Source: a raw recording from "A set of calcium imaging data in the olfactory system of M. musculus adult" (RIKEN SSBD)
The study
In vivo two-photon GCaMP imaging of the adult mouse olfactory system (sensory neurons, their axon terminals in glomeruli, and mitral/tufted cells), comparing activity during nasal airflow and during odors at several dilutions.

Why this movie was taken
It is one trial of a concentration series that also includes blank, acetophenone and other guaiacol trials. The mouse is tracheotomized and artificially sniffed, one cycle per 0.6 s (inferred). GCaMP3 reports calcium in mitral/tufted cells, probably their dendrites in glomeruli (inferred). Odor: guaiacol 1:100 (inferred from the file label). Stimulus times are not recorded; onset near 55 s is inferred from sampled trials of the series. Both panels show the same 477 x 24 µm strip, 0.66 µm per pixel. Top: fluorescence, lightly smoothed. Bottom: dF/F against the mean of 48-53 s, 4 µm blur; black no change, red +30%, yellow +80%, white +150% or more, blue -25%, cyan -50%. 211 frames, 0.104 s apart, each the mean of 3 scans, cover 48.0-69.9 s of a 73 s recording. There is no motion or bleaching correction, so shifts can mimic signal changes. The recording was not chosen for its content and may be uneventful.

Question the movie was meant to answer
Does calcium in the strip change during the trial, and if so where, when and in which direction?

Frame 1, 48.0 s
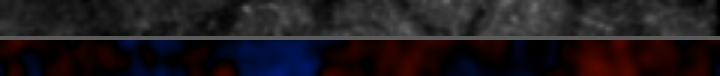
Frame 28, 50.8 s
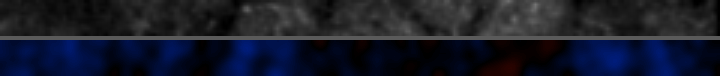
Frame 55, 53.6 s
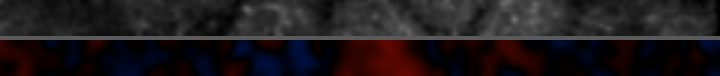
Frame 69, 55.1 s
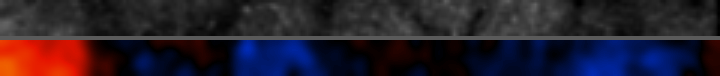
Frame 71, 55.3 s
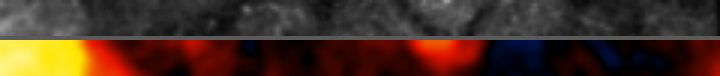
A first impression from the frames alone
Odor shifts a glomerulus's phase within the sniff, and the shift outlasts most of the calcium response. The measurements in the notes put the end glomerulus about 0.05 s behind the opposite-end patches before odor, about 0.14 s ahead during it and still about 0.13 s ahead afterward. By then its mean is only about 17% above baseline and its sniff swing is close to the pre-odor size. Timing therefore stays changed when amplitude has largely returned, so phase could carry an odor trace that amplitude does not. Notes from the series say the 1:300 trial repeats the shift and the blank does not. Advance by receptor current from retained odor, or a change in local inhibition, is inference.

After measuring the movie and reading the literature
Sniff timing stays shifted after odor ends
In one mouse on a fixed artificial sniff, one smell-processing unit moved its rhythmic activity almost a third of a sniff earlier, relative to other units, in both of two guaiacol trials and kept most of that shift for about 7 seconds after the odor appeared to stop, perhaps simply because a weaker response to the odor was still going on.

What cannot be tested comes first: there is no airflow, valve or odor trace, so the cause of the lasting shift and the true odor offset are inferred. The claim covers one glomerulus in one mouse, one trial per dilution.

Each artificial sniff of clean air already moves calcium in several glomeruli. Before odor, the end glomerulus peaks about 0.05 s after the opposite-end patches. With guaiacol it moves to about 0.15 s ahead, and after odor it stays 0.11-0.145 s ahead at 1:100. This happens in 2 of 2 guaiacol trials and in 15 of 15 tiles of the glomerulus in each; a lasting shift occurs in 0 of 3 other trials. Forty-seven two-sniff windows without guaiacol span +0.002 to +0.072 s, and no guaiacol odor or post window falls among them. Acetophenone also advances the phase, less and only during odor.

Could processing have made it? Averaging three scans shifted a simulated lag by less than 0.001 s, and odd, even and paired frames agree within about 0.01 s. Image motion at the sniff rhythm is below 0.02 um, and imposed shifts were recovered. Clipping is 1.6% or less in the end glomerulus. The excerpt ends with the phase still shifted, so recovery is unknown. The strip is a single plane; out-of-focus light is not excluded.

The proposed separation of timing from amplitude holds in 1 of 2 trials, and partly. At 1:100 the mean falls from +107% to a +17-20% plateau and the swing overlaps its pre-odor range. At 1:300 the mean stays near +58% and the swing is doubled. In neither trial does the mean reach baseline. I therefore prefer weak guaiacol drive that persists and keeps setting the timing of a sensitive glomerulus.

Several measurements go against that. Phase at 1:100 keeps advancing while the mean is flat; the odor component left after subtracting the airflow rhythm barely shrinks after odor; and the bright glomerulus swings near antiphase to its odor response afterward, less steadily at 1:300. The acetophenone comparison is imperfect, since its after-odor mean is only +7-8%. A circuit change remains open. Sensory-axon imaging after offset, with airflow and odor traces, would decide.

The nearest paper I opened, PMC7378796, states that mitral cells advance their phase during odor; PMC13066794 reports lasting odor-specific activity after odor. What is left is the persistence of shifted phase, which I did not find in a limited search. The probable source paper, Iwata and colleagues 2017, could not be read and may contain it.

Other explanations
1. Circuit change outlasting the input (inhibition or early drive altered), about 25%. For: full shift at 1:100 with mean down about six-fold and swing overlapping pre-odor values; odor component hardly shrinks; bright glomerulus changes phase after odor. Against: the mean is still raised in 2 of 2 trials where the shift persists; no trial has the shift with a baseline mean. Mechanism untested.
2. Raised calcium or indicator nonlinearity, about 7%. For: timing changes when the mean is high. Against: phase does not follow the mean; after acetophenone the mean is +7 to +8% with swing 5.6-6.1% and no advance. That elevation is smaller than after guaiacol (+18%), so the control is not fully matched.
3. Bleed from neighboring or out-of-focus structures, about 4%. Against: 15 of 15 tiles shift in both guaiacol trials. It may explain part of the acetophenone shift, when the swing fell to about a third.
4. Moving reference or clock drift, about 2%. Opp contributes a minor share; relative lag in the blank stays within its null range.
5. Motion, frame averaging or display artefact, about 2%. Tests negative.
Pure noise is effectively excluded: no overlap with 47 null windows.

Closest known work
NEAREST OPENED: PMC7378796 (passages). Same: states, citing earlier work, that mitral cells use phase advance during odor. Differs: passages read do not treat phase after odor offset. What is left as new: persistence of the shifted phase for about 7 s after apparent offset, 2 of 2 guaiacol trials.
PMC13066794 (passages): mouse bulb and locust odor-specific activity persists after odor, with ON and OFF anticorrelated. Differs: ensemble identity; no sniff-phase result in passages read.
PMC4672005 (passages): mitral/tufted temporal profiles change with concentration and adaptation. Differs: within odor exposure.
PMC3610170 (passages): apparent offset responses can come from sniff bursts. Differs: here sniffing is fixed-rate.
PMC12506969 (passages): airflow sensing in the bulb; cites Iwata 2017.
PMC5179112 (not opened; abstract): respiration gates mitral-layer responses.
Pirhayati et al. 2024 was seen only in a reference list; a search did not return it.

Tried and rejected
Could not be run: raw 35 ms scans, recorded airflow, varied sniff rate, repeats, other mice, the unopened trials of the series.
Came out against the first reader: swing is not back to pre-odor size at 1:300, so the amplitude dissociation rests on one trial. The shift is not exclusive to guaiacol during odor: acetophenone gives smaller advances.
Came out against residual drive: phase not graded with the mean; odor component barely shrinks.
Tested and insufficient to explain the shift: moving reference, motion, spatial patchiness, frame averaging, clipping in the end glomerulus, clock error.
Limits: bright-glomerulus dF/F is clipped during odor (57% and 30% of sampled pixels white at 1:100 and 1:300), so its odor mean is a lower bound and its decoded odor swing unreliable; its phase was also read in the top panel (3.9% clipped). Lag during acetophenone 1:2700 is unreliable (-0.179 to +0.005). Adding a positive amount of the bright glomerulus's post-odor component to the pre-odor rhythm cannot give the end glomerulus's post phase (arithmetic on).

